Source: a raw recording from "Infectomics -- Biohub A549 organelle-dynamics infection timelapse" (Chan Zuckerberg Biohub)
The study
Live A549 human lung adenocarcinoma cells carrying fluorescent reporters are imaged in 3D over time on Mantis, a correlative label-free and light-sheet microscope, with or without virus. The movies listed with this marker are uninfected (well B1) or dengue virus at MOI 5 (well B2), nine fields each.

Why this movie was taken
It is one field of the uninfected control, with no virus or vehicle added, in a systematic collection; it was not chosen for what it shows and may be uneventful. Top: light-sheet fluorescence, green = H2B (nucleus), magenta = CAAX (plasma membrane). Bottom: label-free phase of the same field, one plane. No channel reports infection. 44 frames, 28.1 min apart, from 4 h to 24.13 h after the other wells were infected (taking the archive's 'hours post perturbation' as the first frame); 0.182 µm per pixel. Fluorescence is the archive's projection, perhaps not spanning the cells' whole depth, reduced in size, with fixed contrast and gamma 0.7; the brightest parts can saturate. Bleaching, drift and focus are uncorrected. Fields of one well can overlap, so they are not independent replicates.

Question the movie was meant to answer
How do the nuclei, plasma membranes and overall form of uninfected cells behave over about 20 h, as a baseline for the infected wells?

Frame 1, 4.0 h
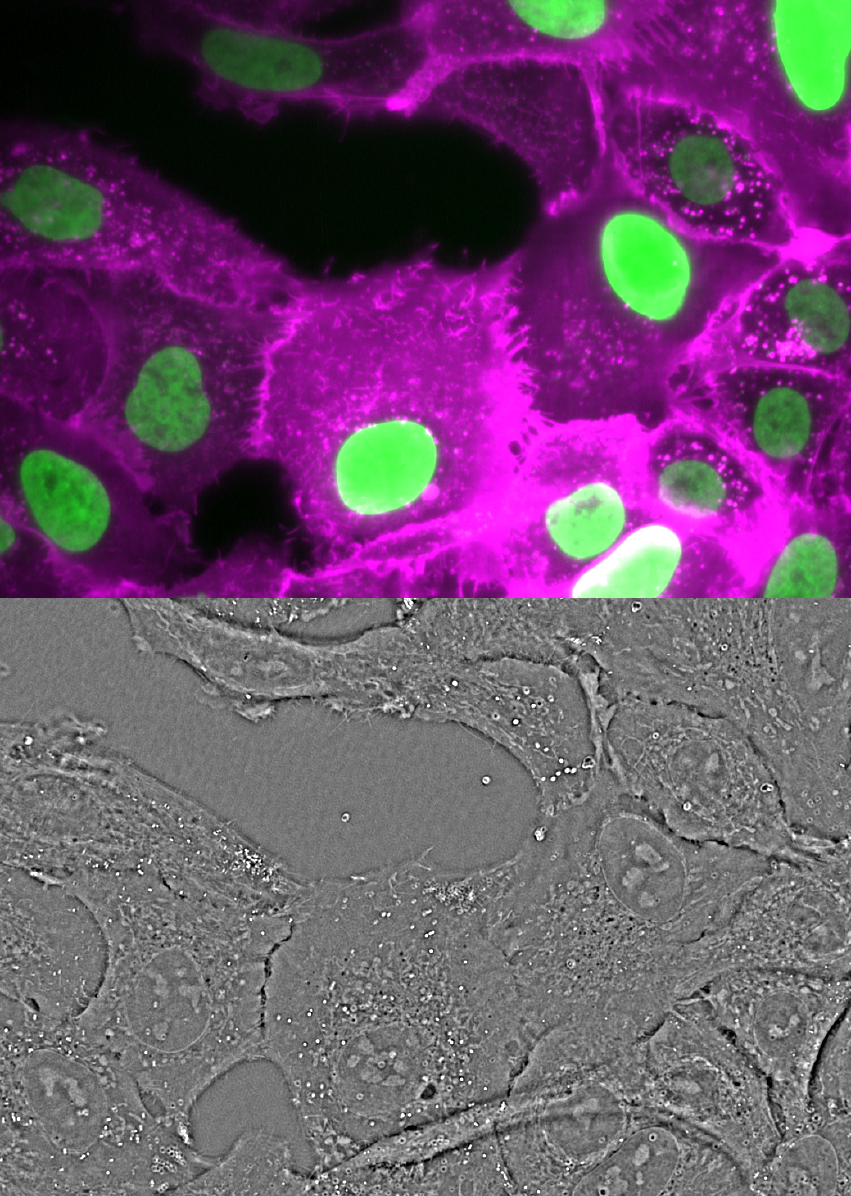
A549 cells are alveolar epithelial tumour cells that spread as a flat, loosely joined sheet, crawl on actin-driven protrusions and divide roughly once a day in culture. Their H2B reporter is built into nucleosomes, so it shows the chromatin. The CAAX reporter carries a lipid tail that holds it in the inner face of the plasma membrane, with some on internal membranes. No virus was added, so the test is how far ordinary migration, crowding, division and occasional death reshape these cells over 20 h.

At 4 h the sheet is well spread but not closed, with cells bordering two areas of bare substrate. Every clearly visible nucleus is in interphase, smooth and oval with no condensed chromosomes, and the phase view shows prominent nucleoli, as expected of cells actively making ribosomes. The large central cell bears finger-like membrane processes where it meets or overlaps its neighbours, probably filopodia or retraction fibres. Several smaller cells hold CAAX-positive puncta around the nucleus, probably endosomes or lysosomes carrying internalised membrane, so puncta alone cannot be read as infection. H2B and CAAX levels differ greatly between neighbours, most likely from unequal reporter expression; cell thickness and overlap also add to the CAAX signal.

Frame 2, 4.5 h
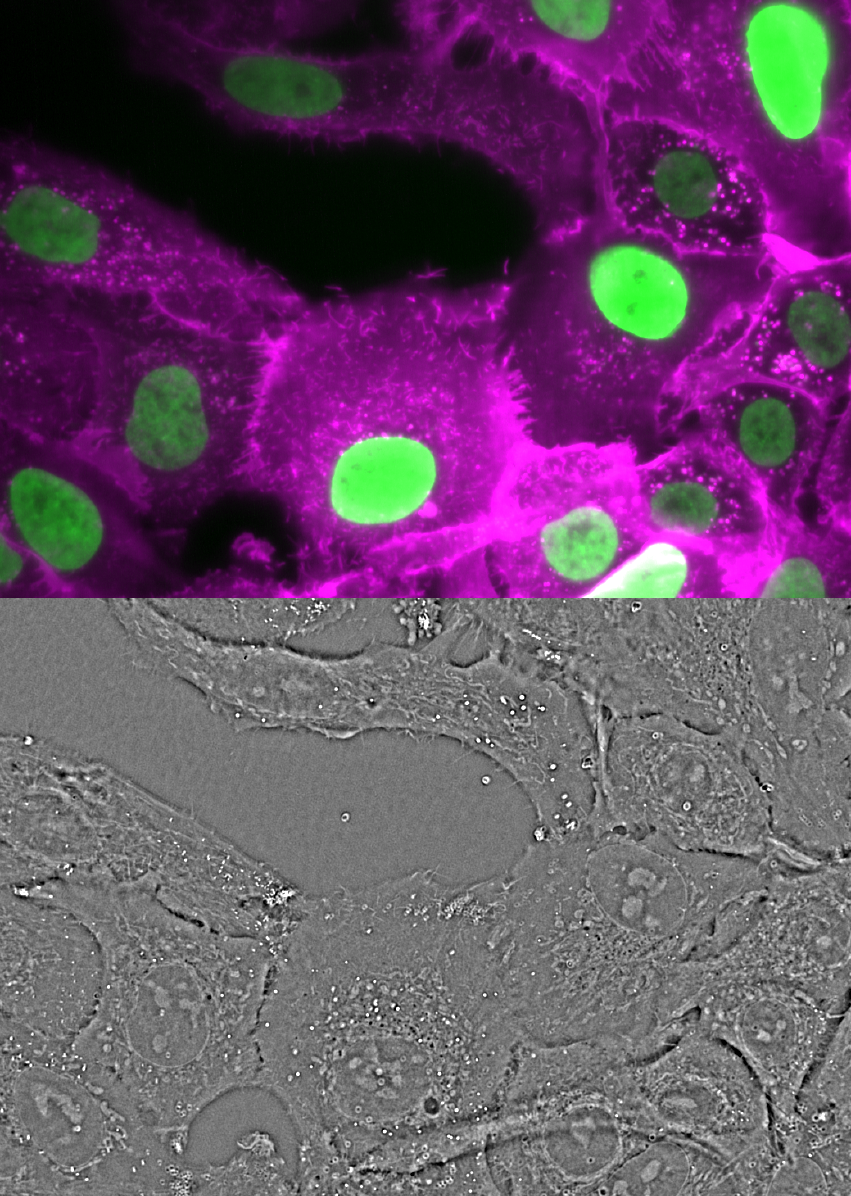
The sheet is remodelling its edges by local protrusion and retraction, without any division or death. Below, a CAAX-rich, folded flap now pushes into the small bare patch, and phase shows the same lip, so this is probably an actin-driven ruffle testing open substrate. The elongated cell above the large gap slides its nucleus about 4–5 µm, mostly along its own length, while its gap-facing edge holds its ground; much of its apparent advance is drift of the whole field. Its upper side pulls away from its neighbour. Fibres span the new opening and the thick membrane fold there is gone, as expected when a crawling cell lets go of its rear or side contacts.

The nucleus beside the gap's inner end turns by roughly 20–30° while its cell stays spread, probably moved by cytoskeletal forces. The nucleoli now visible in its H2B reflect a signal less saturated than before, not reorganised chromatin. Perinuclear puncta persist in the same small cells, supporting a stable baseline trait.

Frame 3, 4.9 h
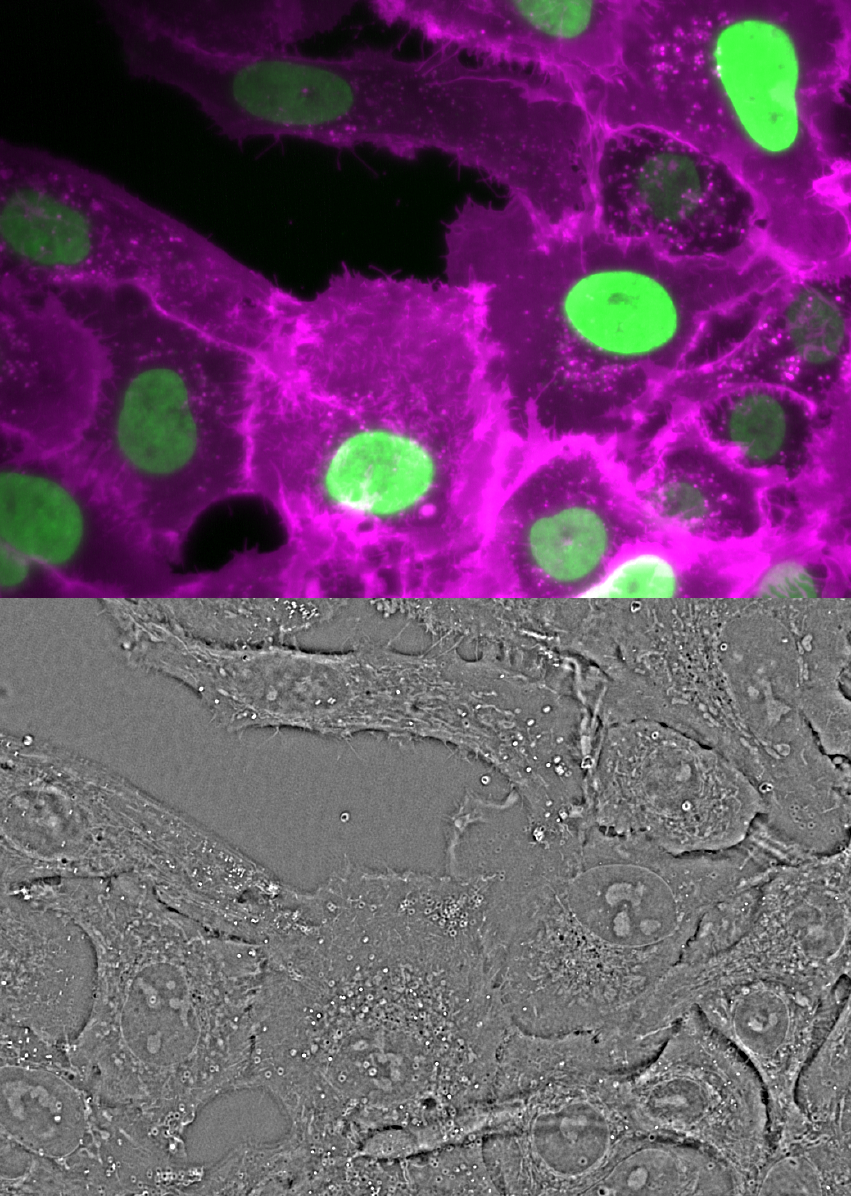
The cell at the inner end of the large gap has begun crawling into it. It has spread a broad, thin lamella about 10–15 µm onto bare substrate, roughly 0.4–0.5 µm/min averaged over the interval. CAAX outlines a spiky front, and phase shows a ruffled edge at the same place, so Arp2/3-driven actin growth with filopodia is the probable engine. Its nucleus turns by a further 30° or so and shifts a few micrometres, but not towards the new front. The edge is therefore leading, with the nucleus probably moved by actomyosin or microtubule forces.

The flap in the small bare patch is gone from both views, so that protrusion was transient and did not close the hole. Folds between the small cells also rearrange. CAAX features now overlie several of their dimmer nuclei, which may reflect a changed imaging depth, so this is not evidence of lost H2B or altered endosomes. No nucleus has entered mitosis.

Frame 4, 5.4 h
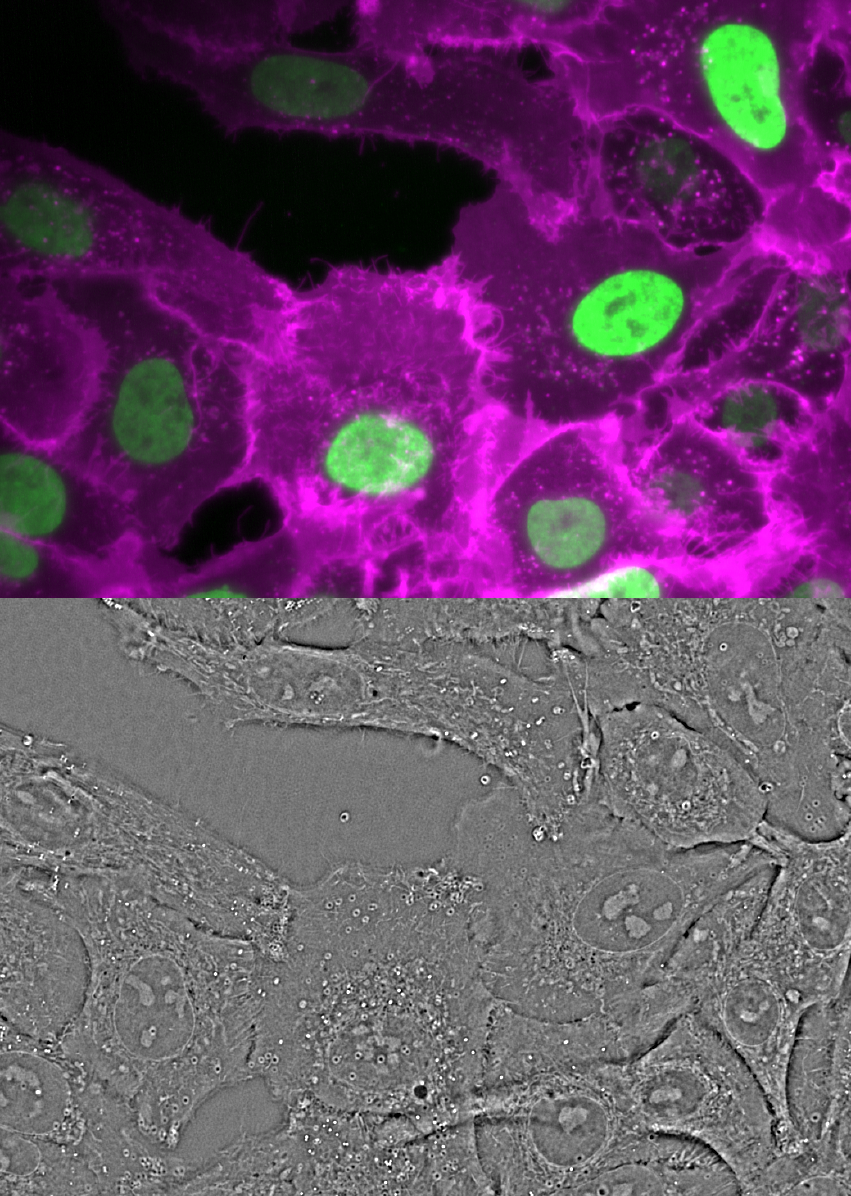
The crawling cell at the inner end of the large gap has paused and is consolidating its lamella rather than extending it. The front has barely advanced, but its CAAX spikes have smoothed out and the folded ruffle seen in phase has flattened, leaving a thin, even sheet. Net actin growth is probably now balanced by retrograde flow and membrane tension, so the first advance was a burst, not a steady crawl.

The nucleus turns again by about 35°, its largest step so far, and its nucleoli turn with it in phase, so the whole nucleus is rotating. It still does not move toward the front.

The central cell's side facing this lamella has become more curled and looped in CAAX, suggesting active ruffling or filopodia where the two cells meet or overlap. Among the small cells at the far side, narrow dark openings appear along some borders, consistent with weak contacts loosening locally, though a shifted imaging depth could contribute. The small bare patch changes outline but stays open, and all clearly visible nuclei remain in interphase.

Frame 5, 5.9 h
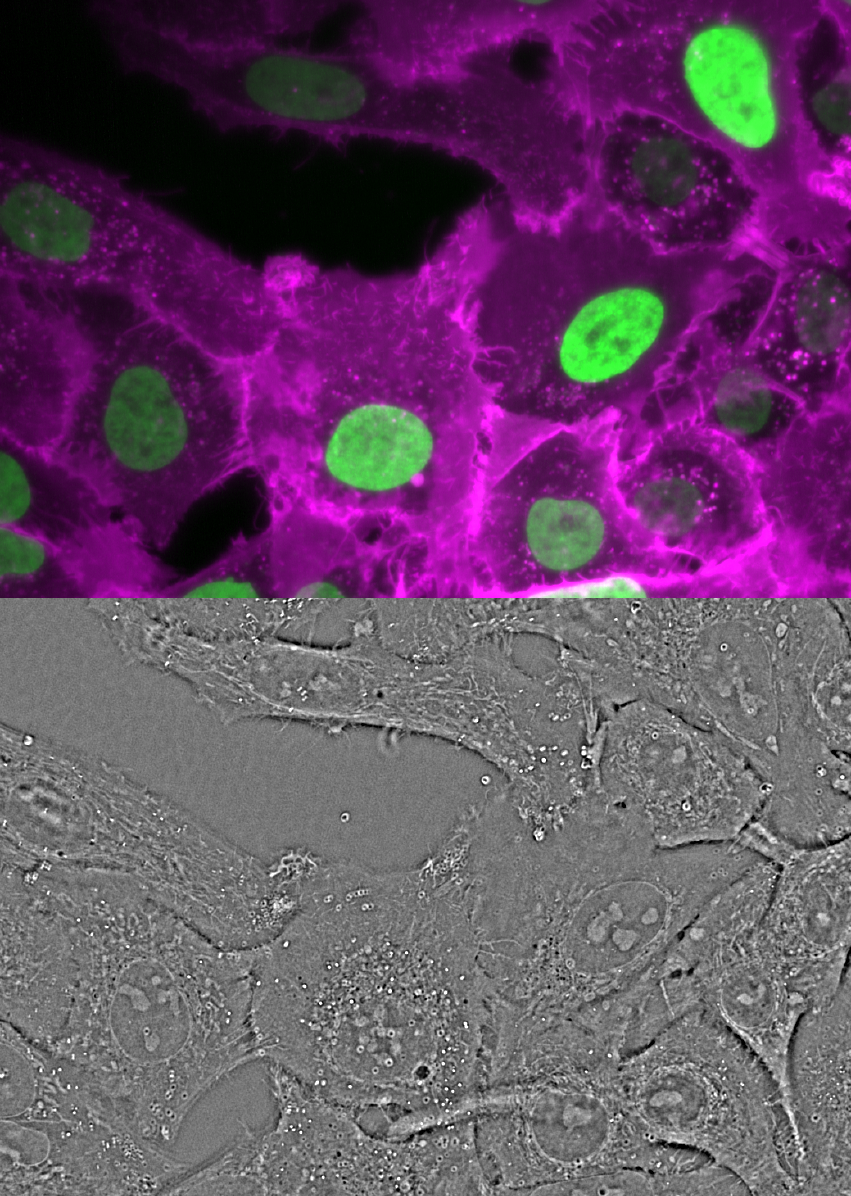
The two cells meeting at the inner end of the large gap are now competing for the same strip of its edge. The central cell appears to have pushed a CAAX-rich arm along the margin that the crawling cell's thin lamella held at 5.4 h, and phase shows a fibrous, ruffled band there. The arm probably overlaps that lamella, although the lamella folding back on itself could look similar. The gap barely shrinks, so membrane is changing hands at the edge more than substrate is being covered.

The central cell's free border has meanwhile lost most of its finger-like processes, while a compact ruffle appears at its junction with the elongated neighbour, suggesting that protrusion has become concentrated at its corners.

The crawling cell's nucleus rotates by roughly another 15–20°, about half the previous step, and drifts a few micrometres away from the gap, so it remains uncoupled from the front. CAAX now obscures the small cells' nuclei less, supporting the earlier imaging-depth reading. The small bare patch stays open, and no mitosis or death is visible.

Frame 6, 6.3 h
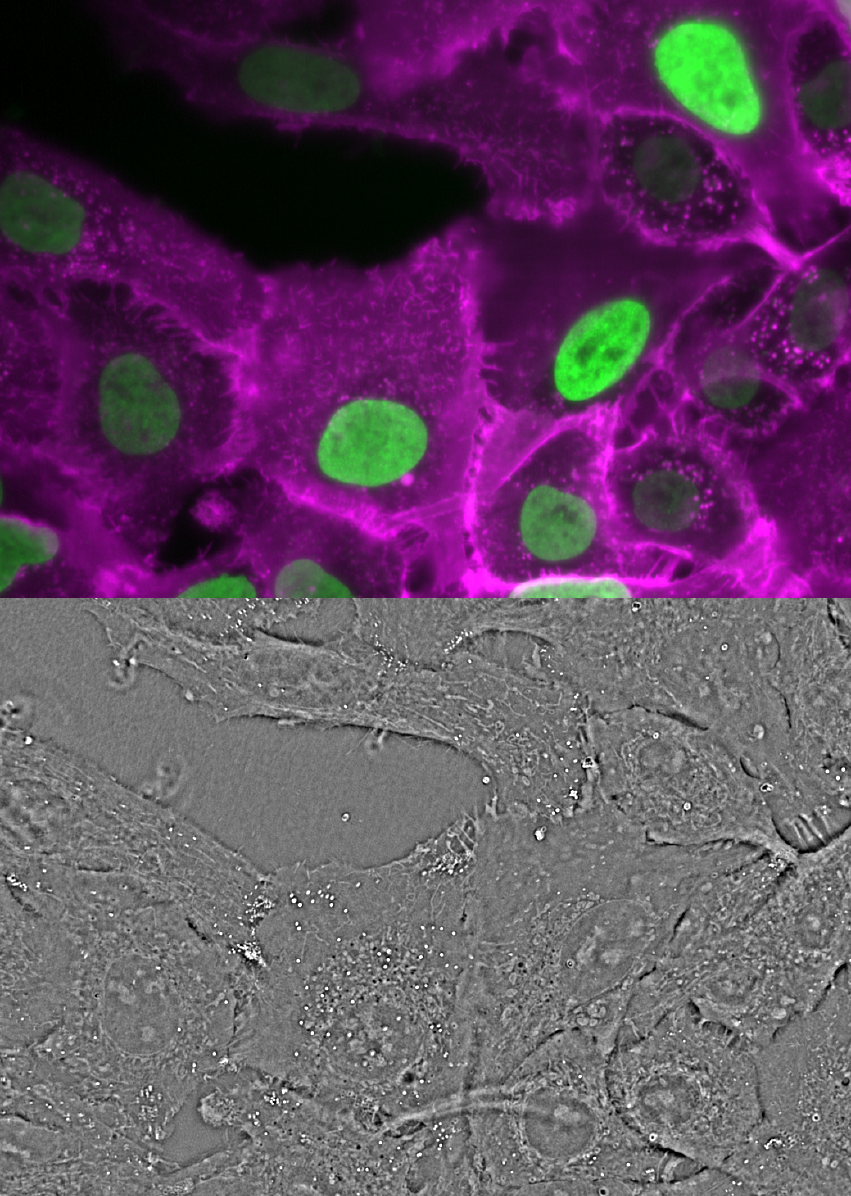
The central cell has settled the contest at the gap by consolidating the strip it took. Its arm has merged into a continuous sheet with a straighter CAAX border against the crawling cell, which favours the arm reading over a folded lamella. The compact ruffle at its other corner has gone, and short, curved CAAX processes now pattern much of its surface. These are probably microvilli or small dorsal folds, as protrusion gives way to spreading, though a shifted imaging depth could also reveal them.

The crawling cell's nucleus turns by under 10°, so its rotation is slowing, yet it slips about 3 µm farther from the gap and still does not follow the front.

A neighbour has again pushed a curled ruffle into the small bare patch, narrowing it; the earlier flap there withdrew, so closure is not assured. Among the small cells, borders draw into a taut, CAAX-rich point, with fibres beside it in phase suggesting contractile pulling. No mitosis or death is visible.

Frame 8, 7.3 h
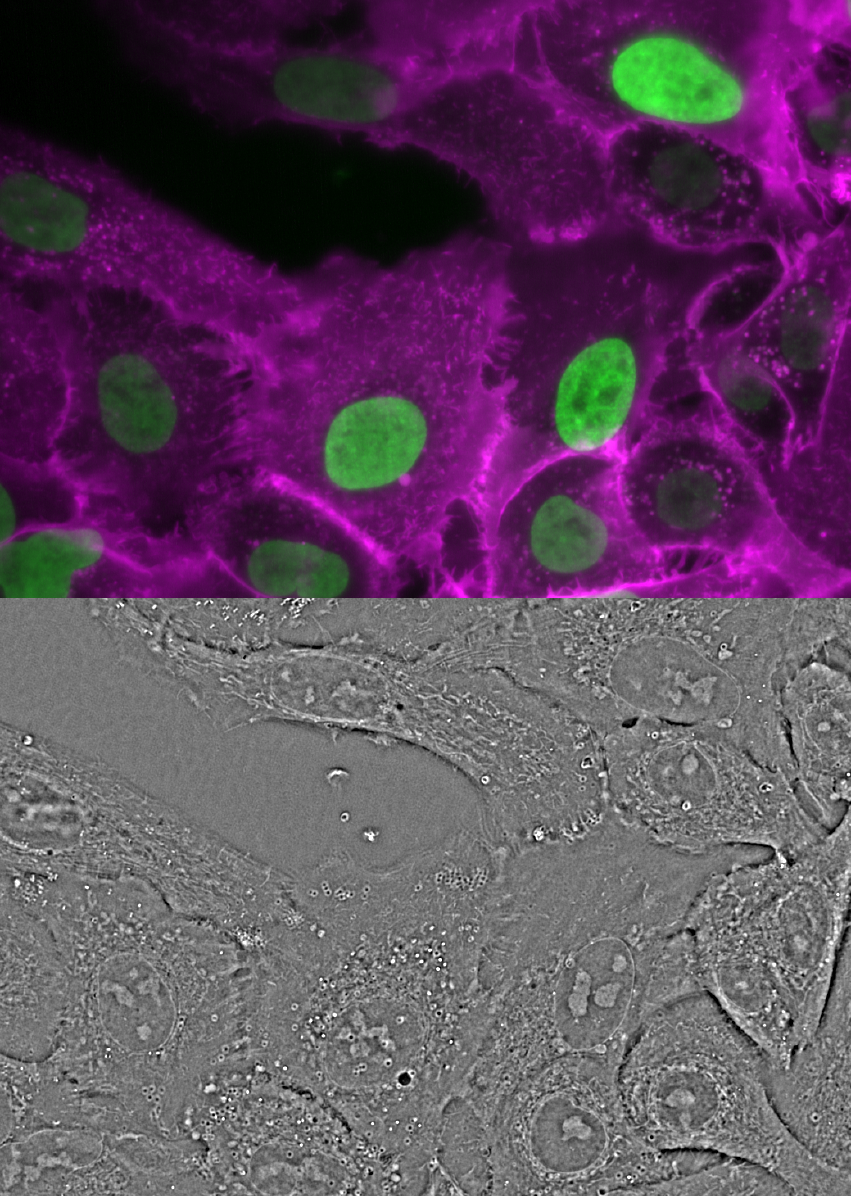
The sheet has closed its small bare patch. In phase the hole is only a sliver at 6.8 h and cell-covered by 7.3 h, as the neighbour below spreads into the site with its nucleus and a thick, CAAX-rich border. Whole-cell advance thus followed the repeated ruffling. The large gap barely changes.

The central cell's straight border with the crawling cell has become spiky and bulges only about 1–4 µm toward it, so the boundary they settled on is still being renegotiated. The crawling cell's nucleus turns another 20° or so and moves roughly 7 µm farther from the gap, coming up against a small neighbour; CAAX over its tip suggests the cells overlap there. The brightest nucleus rotates some 30–35° over the two intervals and travels about 8 µm, so it is turning as it moves rather than spinning in place.

The small cells' taut point breaks up into curled membrane, and two dim nuclei now lie in a compact, sharply edged mass with a pointed tail, probably through contraction and weakening contacts. No mitosis or death is visible.

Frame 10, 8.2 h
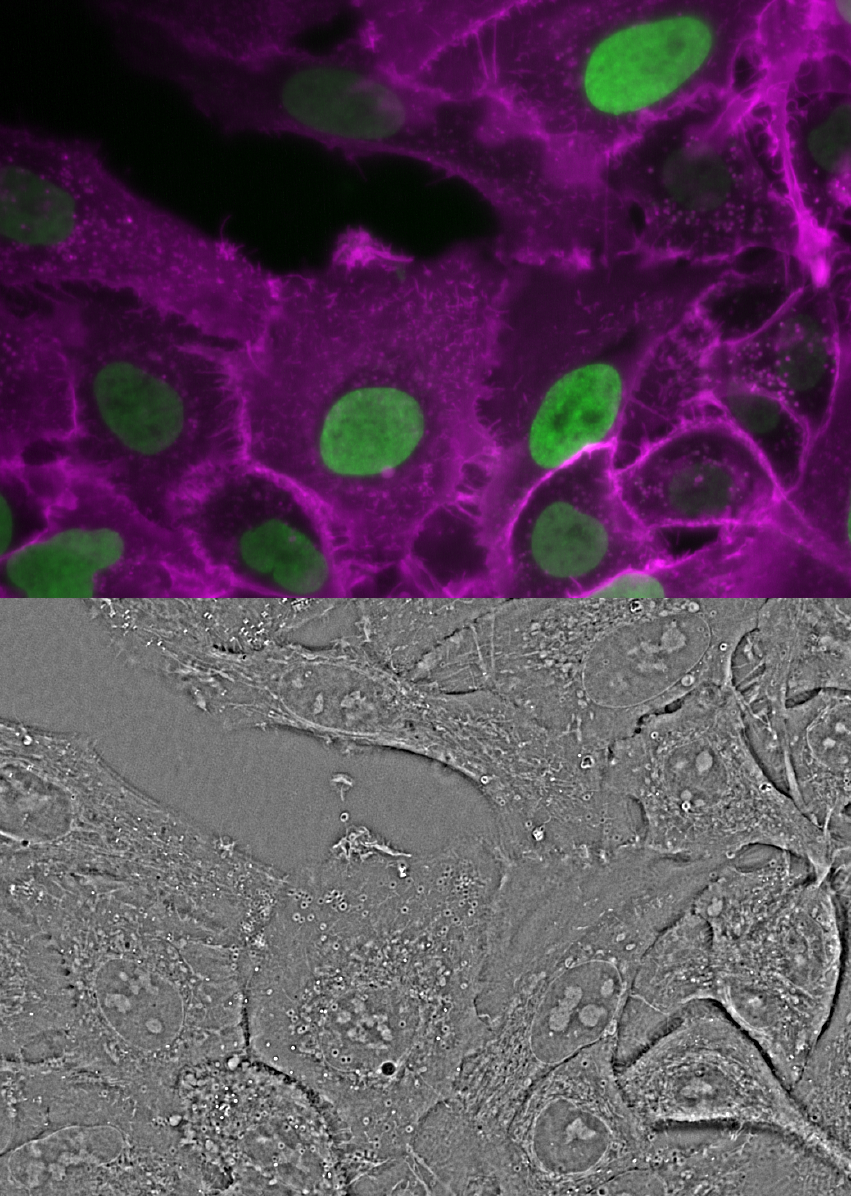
The small cells are now redistributing tension while two of them spread and contract. The compact pair loosens as a thin, CAAX-mottled lamella reaches toward the crawling cell, so their compaction was reversible. The punctate cell below becomes angular, its lower side straightening beside a dark opening, probably through actomyosin contraction against weak contacts. A thick CAAX strand and fibres in phase converge on the pair's upper corner, suggesting that it is an anchored pulling point.

The central cell throws up a folded ruffle at the large gap, barely begun at 7.7 h and obvious in both views by 8.2 h; whether it brings lasting advance is not yet clear. The elongated neighbour's spiky edge pushes onto the crawling cell's territory, while the gap hardly closes.

The brightest nucleus swings roughly another 45° while travelling about 7 µm, so rotation and displacement continue together. The crawling cell's nucleus moves some 4–5 µm, mainly sideways, and turns back by about 15°, reversing its earlier rotation. Its lower side now follows the small neighbour's border, so compression there probably opposes further turning. No mitosis or death is visible.

